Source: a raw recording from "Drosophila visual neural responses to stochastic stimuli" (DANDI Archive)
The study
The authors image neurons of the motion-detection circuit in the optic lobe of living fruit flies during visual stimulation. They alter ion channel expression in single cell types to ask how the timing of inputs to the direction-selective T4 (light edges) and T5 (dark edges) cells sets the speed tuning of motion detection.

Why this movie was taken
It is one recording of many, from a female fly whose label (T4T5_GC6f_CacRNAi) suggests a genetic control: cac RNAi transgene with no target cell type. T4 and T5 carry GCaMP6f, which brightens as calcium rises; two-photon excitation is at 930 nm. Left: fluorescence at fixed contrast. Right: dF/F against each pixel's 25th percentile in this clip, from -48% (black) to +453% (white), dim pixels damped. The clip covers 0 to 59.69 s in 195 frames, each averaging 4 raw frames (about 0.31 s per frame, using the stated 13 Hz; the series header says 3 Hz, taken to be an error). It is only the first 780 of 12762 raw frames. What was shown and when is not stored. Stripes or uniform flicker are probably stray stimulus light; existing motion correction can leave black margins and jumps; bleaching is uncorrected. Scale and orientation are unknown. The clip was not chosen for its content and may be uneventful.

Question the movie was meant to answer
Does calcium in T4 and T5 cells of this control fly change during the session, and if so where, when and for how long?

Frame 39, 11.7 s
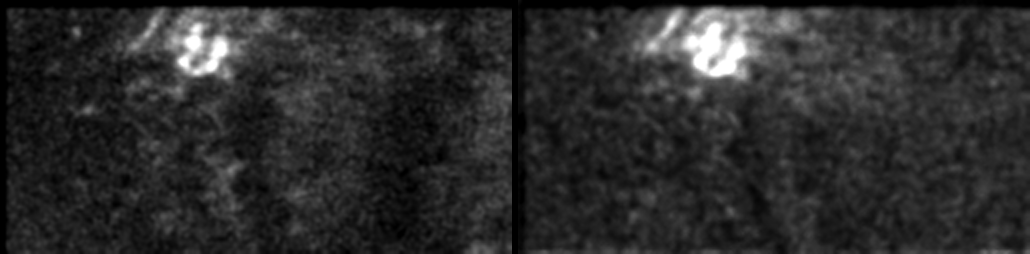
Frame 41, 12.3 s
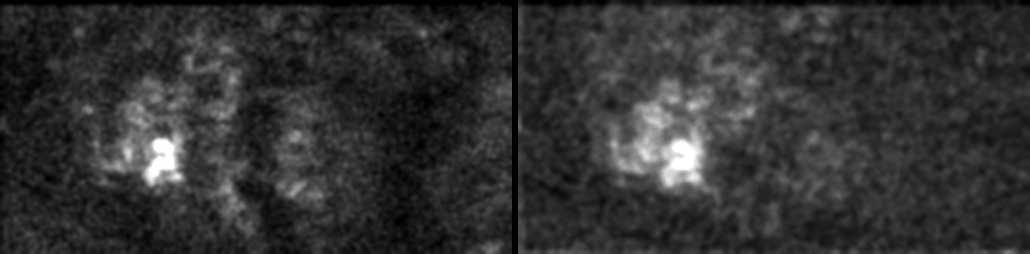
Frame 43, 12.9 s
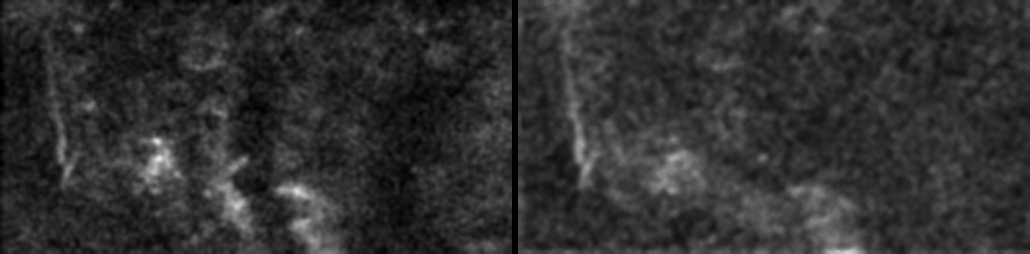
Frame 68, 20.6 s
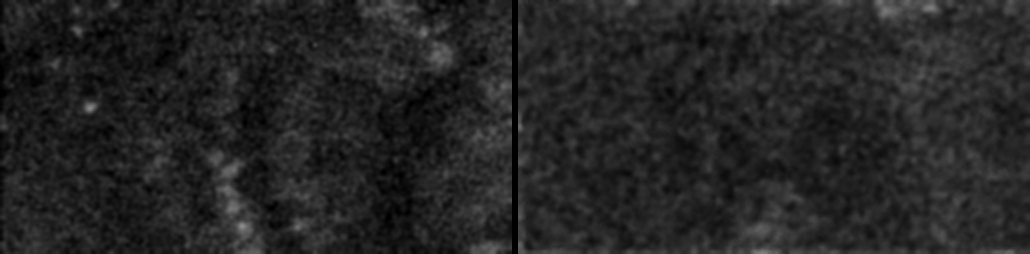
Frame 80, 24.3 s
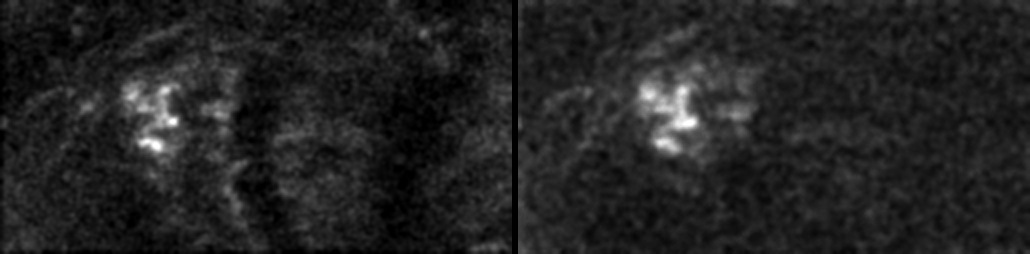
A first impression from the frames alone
Opposite sweep directions recruit adjacent bands: forward sweeps favour the outer band, backward sweeps the clump band. Seen: in the first two bursts the strongest calcium rise is in the band farther from the gap (12.3 and 24.3 s), while the clump band is weak in dF/F. In the third and fourth bursts, which travel back, the near-maximal sites lie in the clump band (33.8 to 35.1 and 46.8 s) and the outer band is weaker. Known: T4 and T5 axons with opposite preferred directions end in separate, adjacent lobula plate layers. Inference: the bands may be two such layers, so this clip could separate direction groups without a stimulus log. The notes treat the reversal only as a change of order within one map. The split is not clean: the outer-band patch is active at 33.2 to 34.2 s and the clump at 13.5 s.

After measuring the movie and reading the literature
Neighbouring nerve-ending layers probably prefer opposite motion directions
In one fly, two neighbouring bands of motion-detecting nerve endings each favoured calcium waves running in one of two opposite directions, a pattern also found in four of five other flies and expected from the known map of motion directions in the fly brain.

The decisive test, direction against order, cannot be run on this clip: each condition occurs once, and both downward waves come first. What follows is what can be said without it.

T4 and T5 cells signal the direction of moving light and dark edges, and their terminals are known to lie in adjacent lobula plate layers by preferred direction. The first reader proposed that two bands here are such layers.

Four calcium waves cross the bands, two down the image and then two up. The outer band responds more to the downward waves (0.266, 0.217) than to the upward ones (0.117, 0.169); the clump band does the reverse (0.196, 0.121 against 0.343, 0.220). That is four of four within-band comparisons, with the predicted sign in 10 and 12 of 12 position blocks. The reader's stronger statement holds in three of four waves: in the fourth the bands are nearly equal.

Background light goes up, down, up and down on a common schedule in six flies, which I read as light, dark, light and dark edges. A map from the two light edges should then predict the two dark ones. It does so, with correct signs in both parts, in four of five other flies. It fails in 15983046, where polarity fits better, and in the main fly it holds only in relative terms: p = 0.018 in a chosen box, 0.093 over the whole field, and the downward-preferring part still responds more to the fourth wave than to the second. The p values are one-sided and uncorrected; two of six survive correction. Polarity also shapes the main fly's responses (p = 0.032).

Could processing have made this? Averaging four raw frames blurs timing to 0.31 s but cannot exchange bands, and registration changes nothing. Boxes mix layers and out-of-focus glow, which would lower selectivity. The 25th-percentile baseline and stray light inflate dF/F, so subtracted data were used, with the same interaction. Excerpting matters most: the first 780 of 12762 raw frames give no repeats.

The likeliest cause is opposite direction preference in adjacent layers, about 85%. It is known: PMC5582866 states the four layers and measures selectivity near 0.8 for edges, and PMC5047565 maps sublayers. The source paper could not be read. Nothing biological is left as new.

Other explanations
1. Order or adaptation (about 5%): not excluded by a direct test. Against: A falls while B rises, just when the wave reverses.
2. Edge polarity instead of direction (about 4%). For: in the main fly the polarity split is also above null (r = 0.24, p = 0.032; whole field p = 0.013, stronger than direction there), and it is strong in 15983402 (r = 0.48) and 15983046 (r = 0.67). Against: each band keeps its preference in both the light and the dark pair, and a polarity mask does not give opposite signs in the four replicating flies. Polarity probably adds to direction.
3. Patchy retinotopy or single-trial variation sampled by coarse boxes (about 3%). For: one trial, S4 near equality. Against: replication in 4 of 5.
4. Motion, focus or margins (about 2%). Against: registration changes nothing. Focus change along depth was not measured directly.
5. Stray light (about 1%). Against: subtraction leaves the interaction unchanged.
Spontaneous waves: unlikely, since activity is timed alike across flies.

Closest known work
Nearest opened: PMC5582866 (Haag 2017, passages). It states, citing Maisak 2013, that T4/T5 project to four lobula plate layers with front-to-back, back-to-front, upward and downward preference, with layer selectivity about 0.8 for gratings and for ON and OFF edges. Same: adjacent layers with opposite preference. Differs: known stimuli, four directions, cleaner selectivity.
PMC5047565 (opened, passages): T4/T5 terminals active in specific sublayers for four cardinal grating directions. Same preparation; no edge waves.
PMC10522332 (opened, passages): T4/T5 imaging with regions sorted by light vs dark edges; no layer map in the passages read.
PMC3830704 (Maisak 2013): not available. PMC5997761, PMC6361130: abstracts only.
Left as new: nothing biological; only that the edge schedule can be inferred from stray light.

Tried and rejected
Wide-field pixel correlations were mixed; neuropil boxes were then chosen after seeing the preference maps, which favours the claim. Repeating on the whole field kept the result in the four replicating flies (p = 0.015, 0.030, 0.002, <0.001) but not in main (0.093) or 15983046 (0.197). A second opposing pair in bands C and D was not accepted: light 0.82 and -0.59, dark -0.15 and 0.06. A medulla reference box gave light -0.61 and dark 0.06 on responses near zero, so indices of weak boxes are unreliable. Raw dF/F carries stray light steps, so subtracted values were used. A fifth light step starts at about frame 186 but is cut off by the clip and was not used. A check failed on a coding error and was rerun as a check.

